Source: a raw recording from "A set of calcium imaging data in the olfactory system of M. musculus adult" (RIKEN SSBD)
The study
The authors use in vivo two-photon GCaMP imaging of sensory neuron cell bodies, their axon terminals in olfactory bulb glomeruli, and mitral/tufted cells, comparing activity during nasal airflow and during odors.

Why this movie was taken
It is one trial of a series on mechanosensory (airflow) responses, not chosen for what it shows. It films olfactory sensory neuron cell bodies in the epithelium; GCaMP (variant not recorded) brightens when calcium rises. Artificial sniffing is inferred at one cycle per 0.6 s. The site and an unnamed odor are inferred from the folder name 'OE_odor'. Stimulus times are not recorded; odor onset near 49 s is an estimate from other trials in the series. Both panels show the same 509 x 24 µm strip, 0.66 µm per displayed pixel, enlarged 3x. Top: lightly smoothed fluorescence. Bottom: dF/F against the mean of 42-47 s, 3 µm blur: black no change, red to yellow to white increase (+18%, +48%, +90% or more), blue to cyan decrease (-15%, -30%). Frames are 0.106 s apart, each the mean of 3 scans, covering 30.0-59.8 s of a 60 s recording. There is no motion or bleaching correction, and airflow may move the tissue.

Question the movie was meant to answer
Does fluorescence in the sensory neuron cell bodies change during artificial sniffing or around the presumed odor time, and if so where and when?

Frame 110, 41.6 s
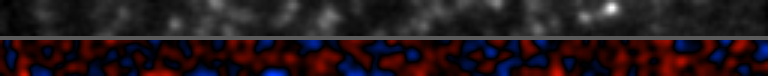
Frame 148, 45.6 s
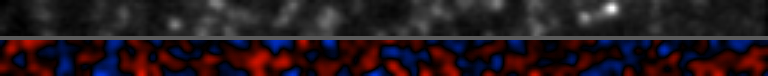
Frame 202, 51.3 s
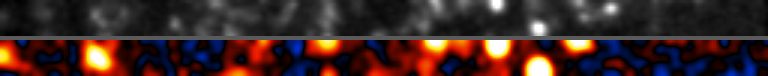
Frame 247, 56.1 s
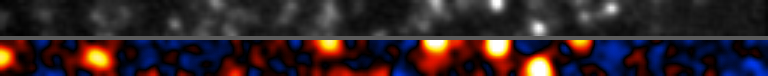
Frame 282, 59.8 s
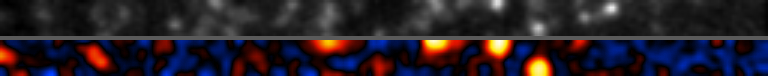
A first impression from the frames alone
Responding neurons decline at very different rates under one shared stimulus. Seen: the responder beside the bright cell's neighbour is at the display limit at 50.4-52.1 s, clearly smaller by 56.1 s and barely above background at 59.8 s, while three upper-edge responders in the middle of the strip stay strongly raised. The notes measured a nearly 80% loss in the first and about 15% in the slowest, with the same contrast in companion trials. Known: calcium-calmodulin reduces CNG channel affinity for cAMP, and calcium extrusion shapes decay. Inference: a common odor fade would not by itself give such different courses, so receptor affinity (a low-affinity cell drops out first as concentration falls), cell-specific adaptation or clearance may differ. Kinetics could serve as a receptor fingerprint.

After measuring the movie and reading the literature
Smell neurons fade at different, repeatable speeds
In one patch of a live mouse's nose, seven strongly responding smell neurons lost between about 24% and 77% of their calcium signal by the end of the recording, each at nearly its own speed in four of four repeat trials, as an earlier mouse study had already described in general form; why they differ was not tested.

Olfactory sensory neurons that see one odor need not stop responding together. In this strip seven cell bodies brighten strongly from about 48.5 s and then fade at different speeds. By the end, the fastest keeps 23-24% of its peak and the slowest 75-77%, in four of four trials. The five others lie between, graded and partly overlapping. The reader's 80% is close; the 15% should be about 24%, and two of the three cells said to stay high lose nearly half.

What is untested comes first. The odor, its dose and its end are unrecorded, and no other odor or dose was available, so the cause of the difference cannot be established here, and all four trials are the same cells in one field.

Could processing have made it? Averaging three scans (0.1 s) is far faster than these seconds-long decays. Smoothing and the thin strip could blend neighbouring cells, which I cannot exclude for the slow one. Display gamma and clipping do not matter: exponents 1.0-1.6 and the separately coded colour panel give the same contrast. The excerpt ends before any strong cell returns to baseline, so 'loss' means loss by 59.8 s, and odor may still have lingered. Background, edge cut, lateral drift and bleaching were tested and do not explain it.

Why rates differ is inference. The two extreme cells half-rise together but fall with time constants near 5 and 26 s. Converged models tested on held-out trials favour cell-specific decay over cell-specific stimulus length in six of seven cells in both folds. Three results point the other way: one cell prefers stimulus length; later-peaking cells fade more slowly (rho 0.87); and when six weak responders are added, weaker ones fade sooner (rho 0.60, p 0.03, n=13), although no such relation exists among the seven strong cells. The first reader's affinity idea, or a nonlinear indicator, therefore stays open. I prefer cell-specific termination at about 0.6. That clearance can set decay while sparing the early response is established from loss of the NCKX4 exchanger (PMC8092659).

The finding is not new in kind. PMC7335155, opened, reports highly diverse kinetics among OSN somata in one field and waveforms remarkably stable across trials with stabilised respiration, and infers diverse receptors. What is left is a set of measured values under artificial sniffing. The receptor-fingerprint idea is untested. The source paper was not found.

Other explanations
1. Low-affinity cells drop out first as odor fades (first reader): about 0.2. For: peak time against end fraction (rho 0.87); weak ROIs fade sooner (rho 0.60, n=13). Against: pulse length alone loses to decay alone in 6 of 7 cells; among 7 strong cells size does not predict decay; half-rise does not track decay (rho 0.08). Needs a dose series; not excluded.
2. Indicator level, buffering or saturation, or a nonlinear indicator that makes small signals vanish early: about 0.12. For: bright cells decline almost linearly; weak ROIs fade sooner. Against: fast and slow extremes have similar peak/F0 (1.94 and 1.69).
3. Several cells in one ROI, especially slow x=436: about 0.05. Cannot be excluded at about 2 µm raw pixels.
4. Motion, focus or edge cut: under 0.03. Small lateral drift, same edge, same ratio in every row, 4 of 4 trials. Axial drift was judged only from the steady brightness of non-responders.
5. Projection, averaging, display or excerpting: see full report; under 0.02 for the contrast itself.

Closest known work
PMC7335155 (opened, passages read), nearest: in vivo GCaMP3 imaging of mouse OSN somata. States that calcium kinetics across OSNs in a field are 'highly diverse' and that each cell's waveform is 'remarkably stable across trials of the same odor when respiration is stabilized' (Supplementary Fig. 1, not viewable), and infers diverse receptors. Same: preparation, phenomenon, stability, inference. Differs: known odors, freely breathing design; passages read give no decay constants. Left as new: only the numbers for 7 cells under artificial sniffing.
PMC8092659 (opened, passages read): loss of the NCKX4 exchanger greatly prolongs termination with little effect on the early phase, so clearance can set decay. Differs: knockout, behaviour.
PMC5696509 (not opened, abstract): fly OSN dynamics depend on the neuron-odorant pair. Differs: insect.
PMC3325939 (not opened, abstract): lobster ORNs show diverse patterns mirrored in calcium. Differs: species.
PMC8059884 (not opened, abstract): diverse glutamate input dynamics to mouse mitral/tufted cells. Differs: bulb.

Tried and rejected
Did not explain the contrast: background scaling 0/1/2, dropping clipped pixels, gray exponent 1.0-1.6, colour-panel decoding, drift and bleaching of non-responders, row-by-row edge test, a common time course. 
Corrected: my first statement that response size does not predict decay holds for the 7 strong cells only; adding 6 weak ROIs reverses it. The first model comparison had not converged and is replaced by a check. 
Dropped: using the 0.6 s ripple to mark odor presence, because in the fast cell it tracks total brightness (about 6-9%) and looks like motion. A late-tau estimate for single weak ROIs was too noisy to use.

